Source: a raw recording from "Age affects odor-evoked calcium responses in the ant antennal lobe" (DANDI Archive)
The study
The authors image odour-evoked calcium in the antennal lobe of living clonal raider ants (Ooceraea biroi) and compare young, nurse-like adults (about two weeks) with older, forager-like adults (about two months). Ants receive general odorants, alarm pheromones or paraffin oil solvent.

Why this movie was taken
It is one of many recordings made across ages, odours and concentrations (3% or 48%), not chosen for what it shows. An 18-day-old clonal line B worker was given 48% ethylpyrazine, a general odorant, triggered from 2.4 to 7.4 s. GCaMP6s in Orco-positive olfactory sensory axons reports calcium in glomeruli (two-photon). Right antennal lobe; up is lateral, right is anterior. Top row: mean of 4 planes 25-70 µm deep; bottom row: mean of 4 planes 85-130 µm deep; glomeruli outside these are missed. Left: fluorescence. Right: dF/F against the first 3 volumes (dark grey none, brighter a rise, black a fall). 40 volumes 1.21 s apart, 0-47.18 s; 0.385 µm per pixel. Aligned in x and y only: depth shifts can give flicker or lobe-wide mottling, and bleaching (uncorrected) slow dimming.

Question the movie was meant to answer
Does calcium in the imaged glomeruli change around the odour, and if so where, when and for how long?

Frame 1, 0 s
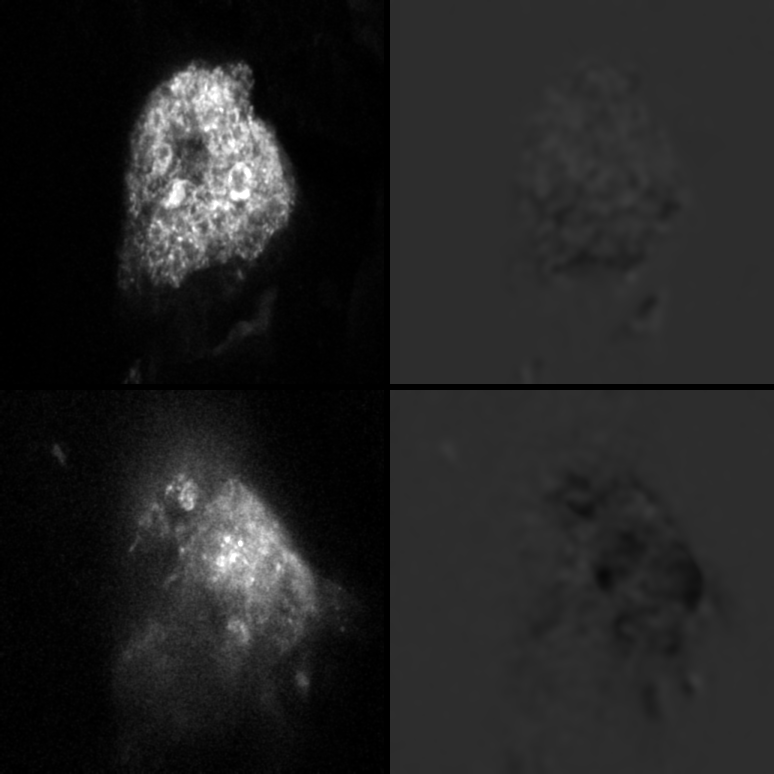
The Orco-positive sensory neurons of this worker's antenna are at rest before the odour, and their axon terminals fill the right antennal lobe with baseline GCaMP6s fluorescence. Each axon ends in a glomerulus, a knot of neuropil where axons from neurons sharing a receptor are thought to converge and synapse onto projection neurons and local interneurons, which are unlabelled here. The shallower slab is packed with small glomeruli, a few outlined as bright rims of axon terminals around dimmer cores; the deeper slab is hazier from scatter, with a bright punctate cluster near its centre and a small separate glomerular group posterolaterally. Resting brightness mixes reporter level, axon density and calcium, so bright glomeruli are not necessarily active.

In insects generally, an odorant opens receptor–Orco channels in antennal dendrites, spikes travel down the axon, and calcium enters the terminals. Ethylpyrazine, triggered at 2.4 s, tests which glomeruli receive such input, and for how long.

No glomerulus stands out above baseline now. The deeper slab shows weak dips, mainly at its anterior edge and centre. Because this volume is part of its own baseline, these mean only that it differs slightly from the next two, probably through small depth shifts, though spontaneous fluctuation is possible.

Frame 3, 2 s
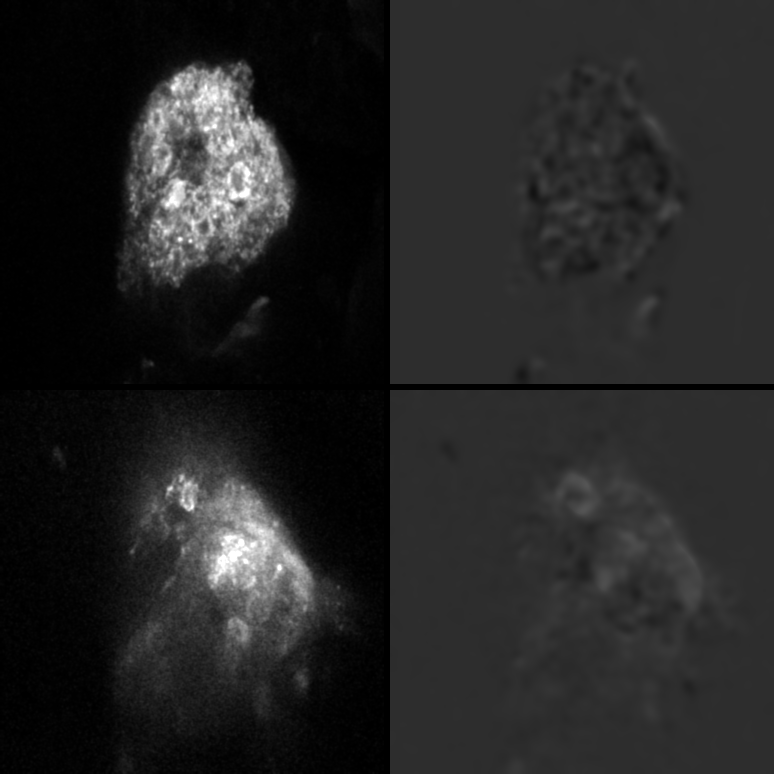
The sensory axons have probably not yet responded to ethylpyrazine: this volume was acquired just as delivery was triggered, and odour still has to reach the antenna before spikes can load the terminals with calcium. In the deeper slab, the posterolateral glomerular group, the central cluster and the anterior margin are now slightly above baseline, in largely the same places that dipped at 0 s. All three volumes define the baseline, so a dip in one must be offset by a rise in the others.

Movement in depth explains this best. The central cluster looks broader and brighter, the shallow slab is mottled with paired light and dark edges, and a labelled process medial to the lobe changes shape as well. A weak spontaneous rise in the deep terminals remains possible, but no single glomerulus has clearly switched on. If this volume did catch an early response, including it in the baseline would slightly understate later rises.

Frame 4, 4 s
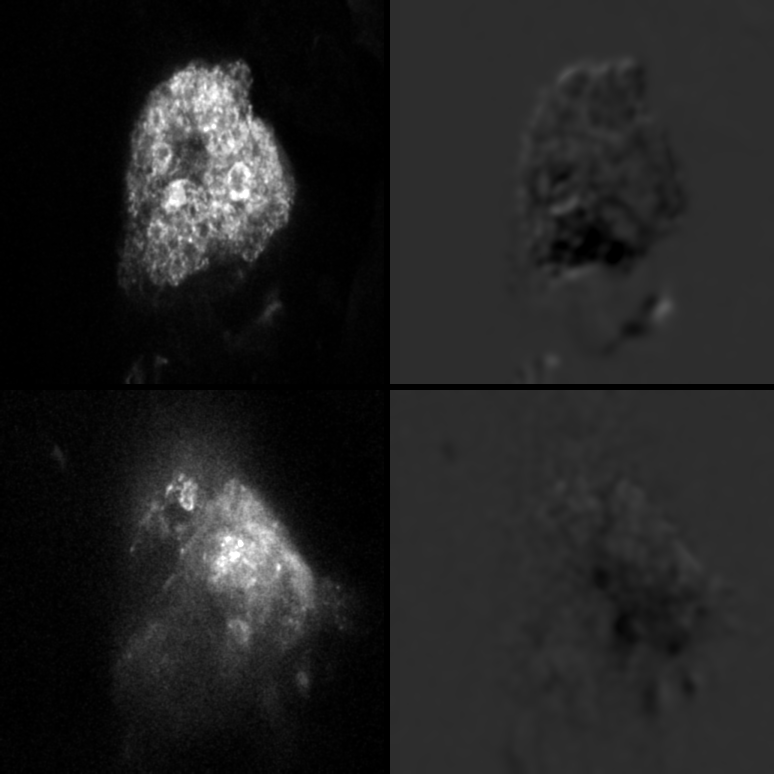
About 1.6 s into ethylpyrazine delivery, the sensory axons show no clear calcium rise in any glomerulus. The main change is a drop: terminals in the medial part of the shallow slab fall well below baseline, and the medial and anterior part of the deeper slab dims more weakly.

Tissue movement, probably a tilt or shift in depth, explains most of this. The labelled process medial to the lobe has changed shape, leaving paired rise and fall, thin bright rims appear along the lateral and medial lobe margins, and the bright posterior glomerulus looks broader with an arc of rise beside a dip. A true fall in calcium, through receptor inhibition or GABAergic suppression of the terminals, remains possible, but it would not move the process.

The posterolateral group and anterior margin have returned close to baseline, supporting the view that their rise at 2 s was not an odour response. A small response could be hidden by this movement.

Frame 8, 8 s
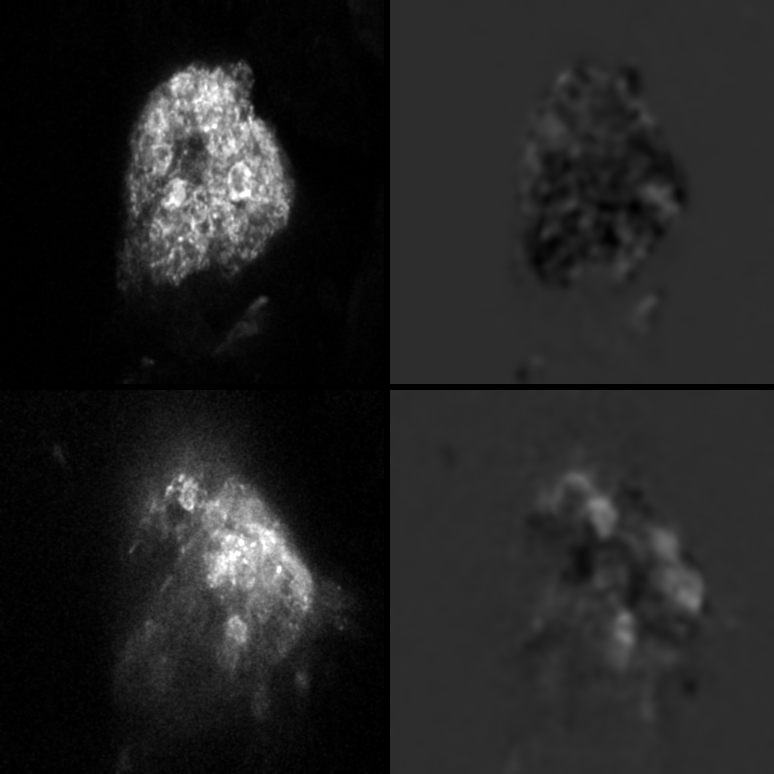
Sensory axons in a few glomeruli may now be answering ethylpyrazine, on top of continuing tissue movement. The posterolateral glomerular group changed first: about 2.4 s after the trigger its terminals formed a weak ring, about 10% above baseline, and it stayed raised while the shallow slab held nearly the same pattern. The deep anterior margin rose about a second later. A local, staggered rise during odour suggests calcium entry in selected axons, probably those whose receptors bind ethylpyrazine.

At about 8.5 s, roughly a second after the odour trigger ended, the anterior margin, a small medial glomerulus and a patch beside the posterolateral group brightened together, each by about a quarter. In the shallow slab, a small patch at the anterior margin, first visible at 6-7 s, also stands out from its dimming surroundings. Odour lingering at the antenna and slow GCaMP6s decay could sustain a response.

Movement alone explains this less easily: the medial process has returned almost exactly to its shape at 2.4 s and the shallow medial dip has eased, yet these deep glomeruli were then at most about 10% above baseline. The shallow mottling has broadened, however, so depth is not fully matched.

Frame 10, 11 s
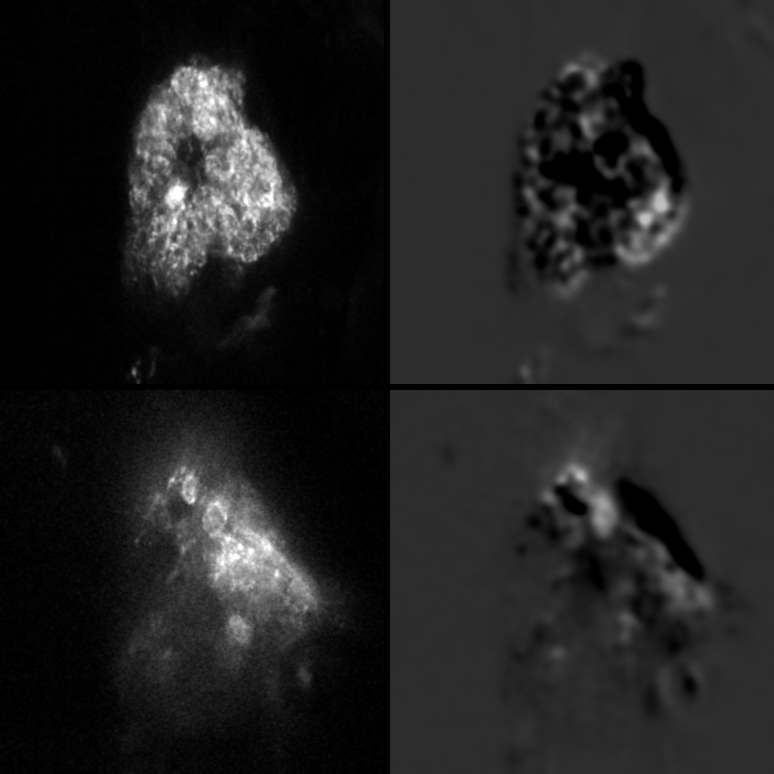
The antennal lobe lurches between about 9.7 and 10.9 s, so most of the new signal reflects different tissue entering each slab, not sensory axons changing their calcium. The anterolateral edge retreats in both slabs, a notch opens in the medial margin of the shallow lobe, its dark core widens, and its ring-shaped anterior glomerulus gives way to other neuropil. Muscle contraction or body movement could displace the brain this way; an odour-triggered movement is only a guess.

The volume before the lurch is more informative. About 2.3 s after the trigger ended, the patch beside the posterolateral group had risen further, to nearly 40% above baseline, and resolved into a ringed glomerulus; the posterolateral group also stayed raised. The small medial glomerulus and the more medial anterior patch had fallen by more than half, while the more lateral anterior patch barely changed. That favours lingering calcium in the ringed glomerulus's axons, and a brief response or depth shift where signal fell.

The lurch itself tests this. It pushes the lateral anterior patch below baseline but leaves the ringed glomerulus almost unchanged, so that rise is less sensitive to position than the others. Partial arrival in the slab remains possible.

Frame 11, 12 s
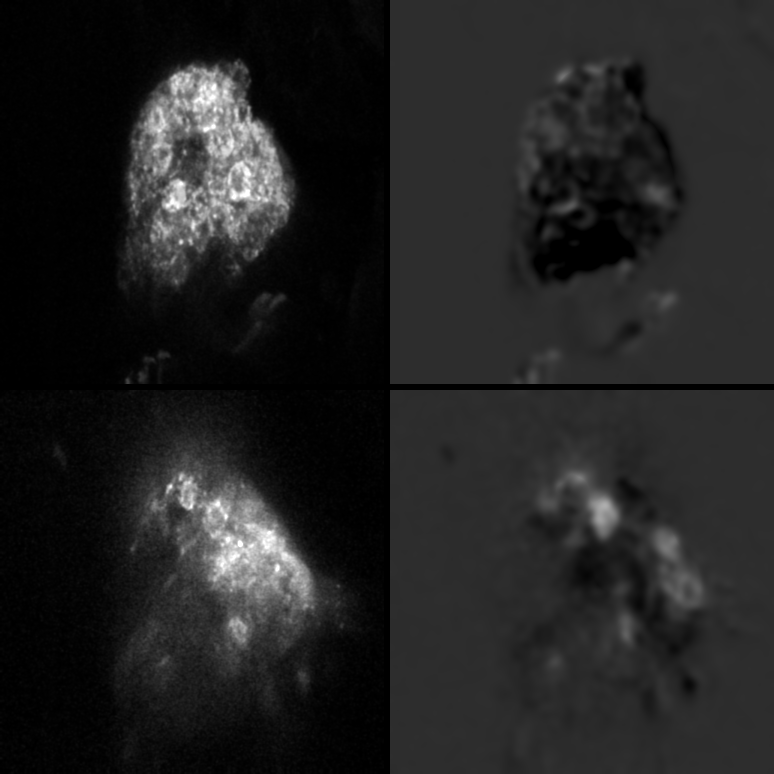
The antennal lobe springs partly back from its lurch within one volume, confirming that most of the change at 11 s was displaced tissue. The ring-shaped anterior glomerulus returns to the shallow slab, the anterolateral edge largely recovers, and the coarse mottling fades. Recovery is incomplete: the medial shallow neuropil stays well below baseline, the notch remains, and the medial process is now forked, so the lobe is probably still tilted or at a different depth.

In the deeper slab, the ringed glomerulus beside the posterolateral group is now nearly 50% above baseline, about 4.7 s after the trigger ended. It has climbed gradually since 8 s, through the lurch and the partial return, which favours calcium still raised in its sensory axons; a lasting depth offset could add to it. Two anterior-margin patches, one ring-like, are raised again. This weakens my suggestion of a brief response in the medial one: a rise that fades and returns as the lobe moves more probably follows position, although displacement could also have temporarily hidden sustained calcium.

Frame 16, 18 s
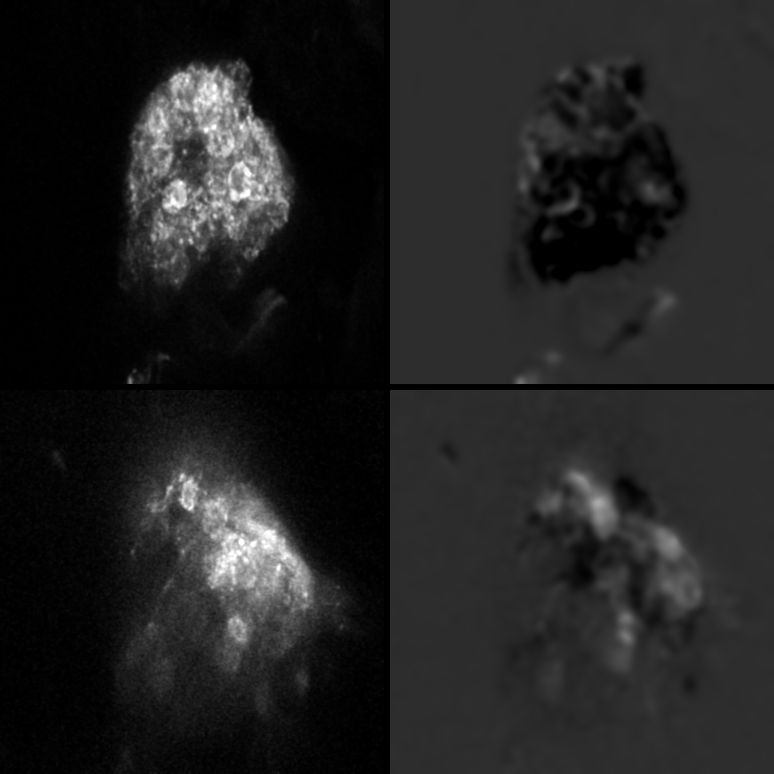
The sensory axons show no complete return to rest and no new glomerular response, although ethylpyrazine delivery ended about 11 s ago. The ringed glomerulus beside the posterolateral group peaked near 12-13 s and has begun to weaken, from nearly 50% to about 40% above baseline. The anterior-margin patches stay raised without steady decay, and the small medial glomerulus flickers strongly.

Persistence alone does not rule out calcium. In Drosophila, some sensory axons stay active after odour offset, although most return to baseline within 20 s [PMC5960692], and in a worker of this study given 48% isopropanol the deep terminals stayed bright for more than 15 s after delivery. A depth offset remains a good explanation for the flat anterior plateau. It may also contribute to the ringed glomerulus, which looks less sharp than at 10-11 s.

The shallow terminals show movement clearly. Their medial dip eases near 13-15 s, when the medial process also lies closer to its starting position, then deepens and spreads anteriorly by 18 s as the process shifts away again. Inhibition or bleaching alone would not produce this shared reversal.

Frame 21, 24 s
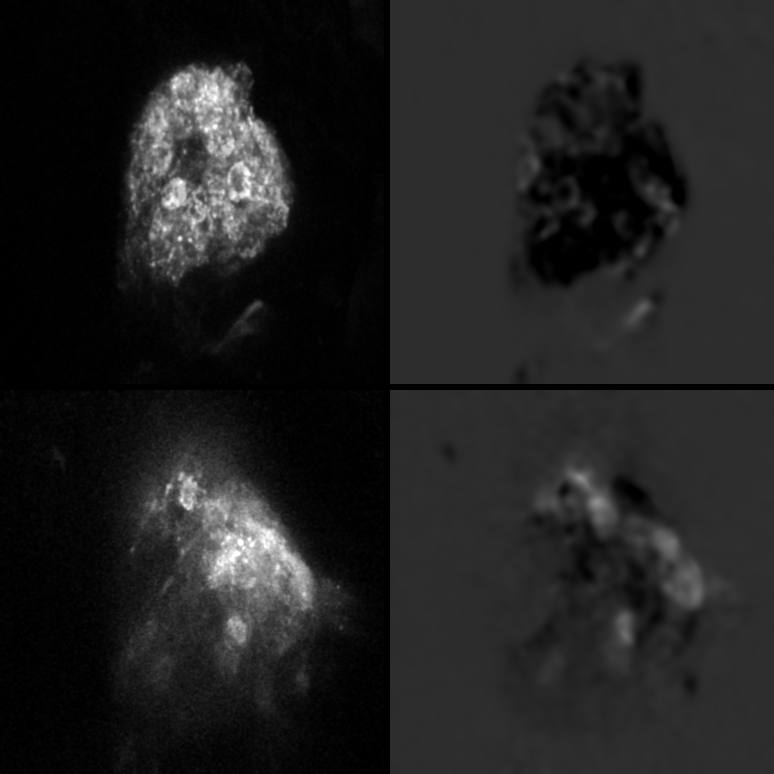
The sensory axons in the ringed glomerulus beside the posterolateral group are losing signal steadily, about 17 s after ethylpyrazine delivery ended. This glomerulus drops from about 40% above baseline at 18 s to little more than 20%, falling a little in each volume. A slow, smooth fall of this kind fits calcium clearing from the terminals, although bleaching and drift also lower it. No other glomerulus joins it and no new response begins: the anterior-margin patches and the small medial glomerulus remain raised, with flicker rather than steady decay.

That flicker points to a lobe that keeps rocking. The more medial anterior patch blurs slightly at about 21 s, recovers, nearly disappears at about 23 s and returns within one volume, while the small medial glomerulus looks strong. At 23 s the dip along the anterolateral edge also lengthens, as if that edge had retreated. A tilt would carry one glomerulus into the slab as another leaves; alternating calcium is less likely.

The lateral shallow terminals, near baseline at 18 s, are now dimmer. Slow bleaching may contribute to this wider loss, alongside depth drift. It does not show that these axons are inhibited.

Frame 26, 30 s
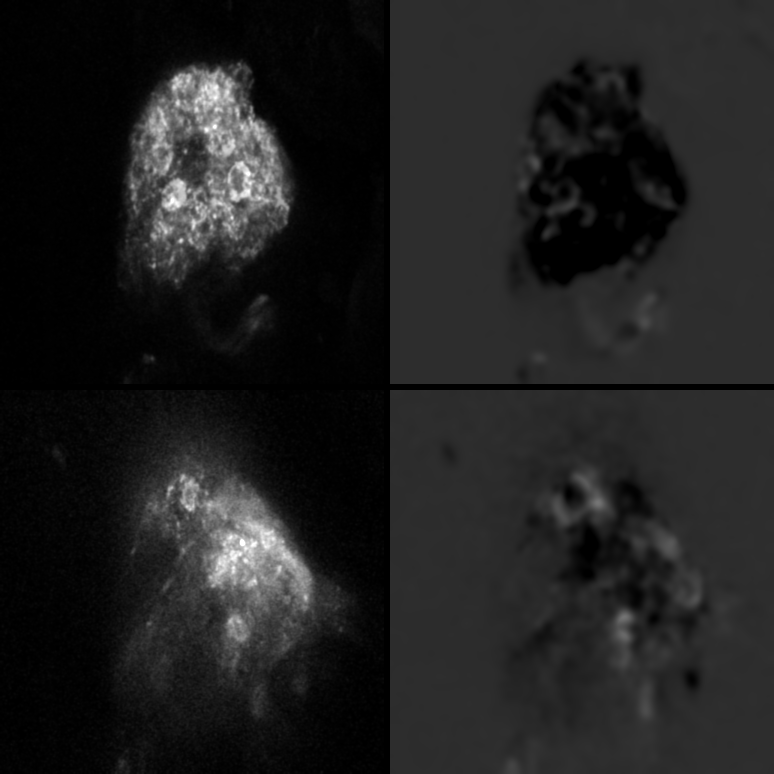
The raised signal in the deep sensory terminals is fading, and its parts fade in different ways. About 20 s after ethylpyrazine delivery ended, the ringed glomerulus beside the posterolateral group has sunk smoothly from about 20% to about 6% above baseline, without rebound; this is still compatible with slow calcium clearance plus bleaching.

The other glomeruli behave more like moving tissue. The two anterior-margin patches and the small medial glomerulus weaken together, reaching a low near 28 s. The medial glomerulus then brightens sharply within one volume while the more medial anterior patch stays faint, and that patch is a thin ring by 30 s. Calcium clearing from axons should fall smoothly; this rebound fits continued shifts in depth. The shared low means the rocking is not the simple seesaw I described at 24 s.

Tissue entering the slab supports this: a labelled strand medial to the small glomerulus, glimpsed at 21-22 s, is bright again at 29-30 s, and the medial process in the shallow slab has curved into a broader hook. A small bright spot has also emerged medial to the posterolateral group, too late to be a direct response to the odour. Shallow terminals along the anterior edge dim further, probably from drift plus bleaching.

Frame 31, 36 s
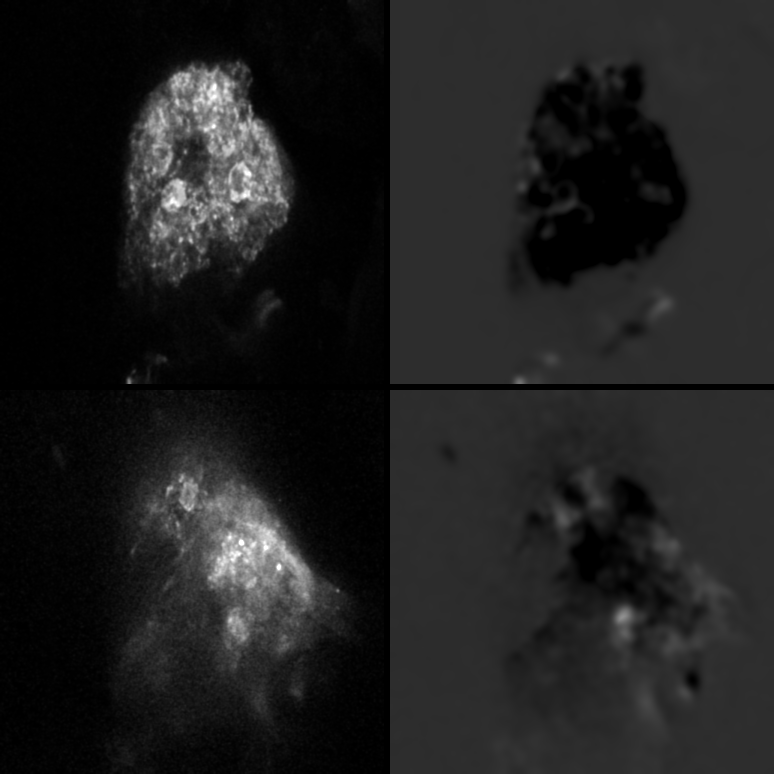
The antennal lobe keeps moving between recurring positions, and the sensory axons show no distinct ethylpyrazine response about 29 s after delivery ended. The ringed glomerulus beside the posterolateral group is back near its starting brightness by about 32-33 s and slightly below it by 36 s, though still brighter than its dimming surroundings.

At 34 s the deep anterior-margin patches, small medial glomerulus and labelled strand medial to it all brighten together. One volume later they fade, the medial glomerulus almost completely; by 36 s that glomerulus is bright again, but the anterior patches are not. The medial process in the shallow slab changes as well: it is a curved hook at 30, 31 and 34 s but loses that hook at 33, 35 and 36 s, when labelled tissue farther posteromedially tends to appear instead. Tissue shifting in and out of the slabs explains these linked changes better than calcium, because GCaMP6s decay would rarely erase and restore a signal between volumes.

The shallow terminals keep dimming gradually, and by 36 s the loss covers nearly the whole lobe. That is probably positional drift on top of slow bleaching, not evidence of inhibition.

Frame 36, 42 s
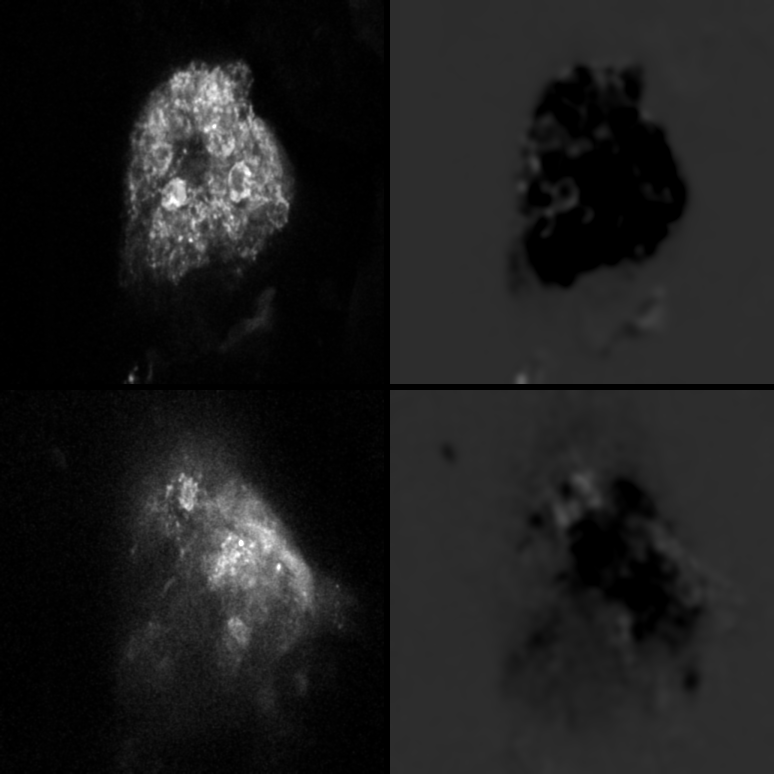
The antennal lobe is still shifting in depth, and about 35 s after ethylpyrazine delivery ended its sensory axons show no distinct odour response. The deep small medial glomerulus is bright at 36 s, faint at 38 s, bright again at 39 s, then fades slightly below baseline by 42 s. Calcium would have to clear and reload within single volumes to do this, and the medial process changes too, from short at 36 and 39 s to extended at 38 and 42 s. The anterior-margin patches do not share this flicker; they decline gradually to just below baseline. In the shallow slab, glomerular rims beside the dark core and at the anterior margin are sharper by 42 s, as expected if the tissue sits at a different depth.

The deep central terminals dim further, probably from drift plus bleaching; inhibition this late is unlikely. The ringed glomerulus beside the posterolateral group is now below baseline as a whole. The weak rise still visible nearby lies along its edge toward the posterolateral group, on that group's rim and in the spot medial to it that emerged late, which fits tissue drift better than odour-driven calcium.

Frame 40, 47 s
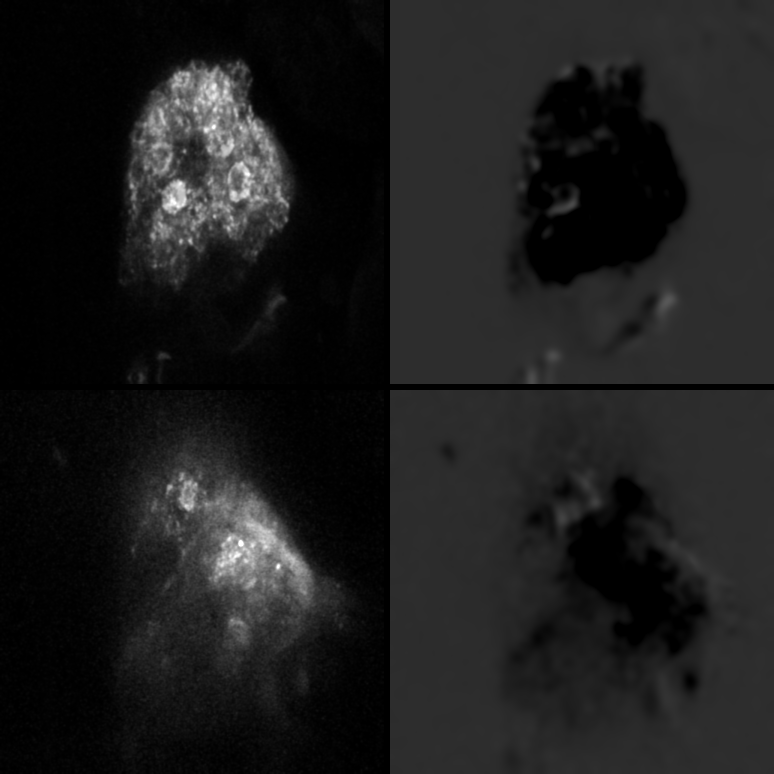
The recording ends with no ethylpyrazine response still recognisable in the sensory axons, about 40 s after delivery stopped, and with the antennal lobe still moving. The deep small medial glomerulus recovers slightly at 45-46 s as the labelled strand medial to it brightens, then drops well below baseline by 47 s as the strand fades. In the shallow slab, a notch reopens in the medial neuropil by 46-47 s, while the medial process narrows, leaving paired rise and fall. Tissue crossing the slabs explains this better than calcium.

Nearly all shallow terminals and the deep central ones remain below baseline, probably from drift plus bleaching; their glomerular outlines persist. The ringed glomerulus beside the posterolateral group is about 15% below baseline, having lost its rise; only its edge toward that group and a late-emerging spot medial to the group stay weakly raised.

This ringed glomerulus is the best candidate for a response: it rose from about 8 s, peaked near 12-13 s at nearly 50% and sank slowly without the flicker of its neighbours. The weaker posterolateral rise began earlier, during the odour, but is harder to separate from movement. A small response, or one in glomeruli outside these slabs, could have been missed.

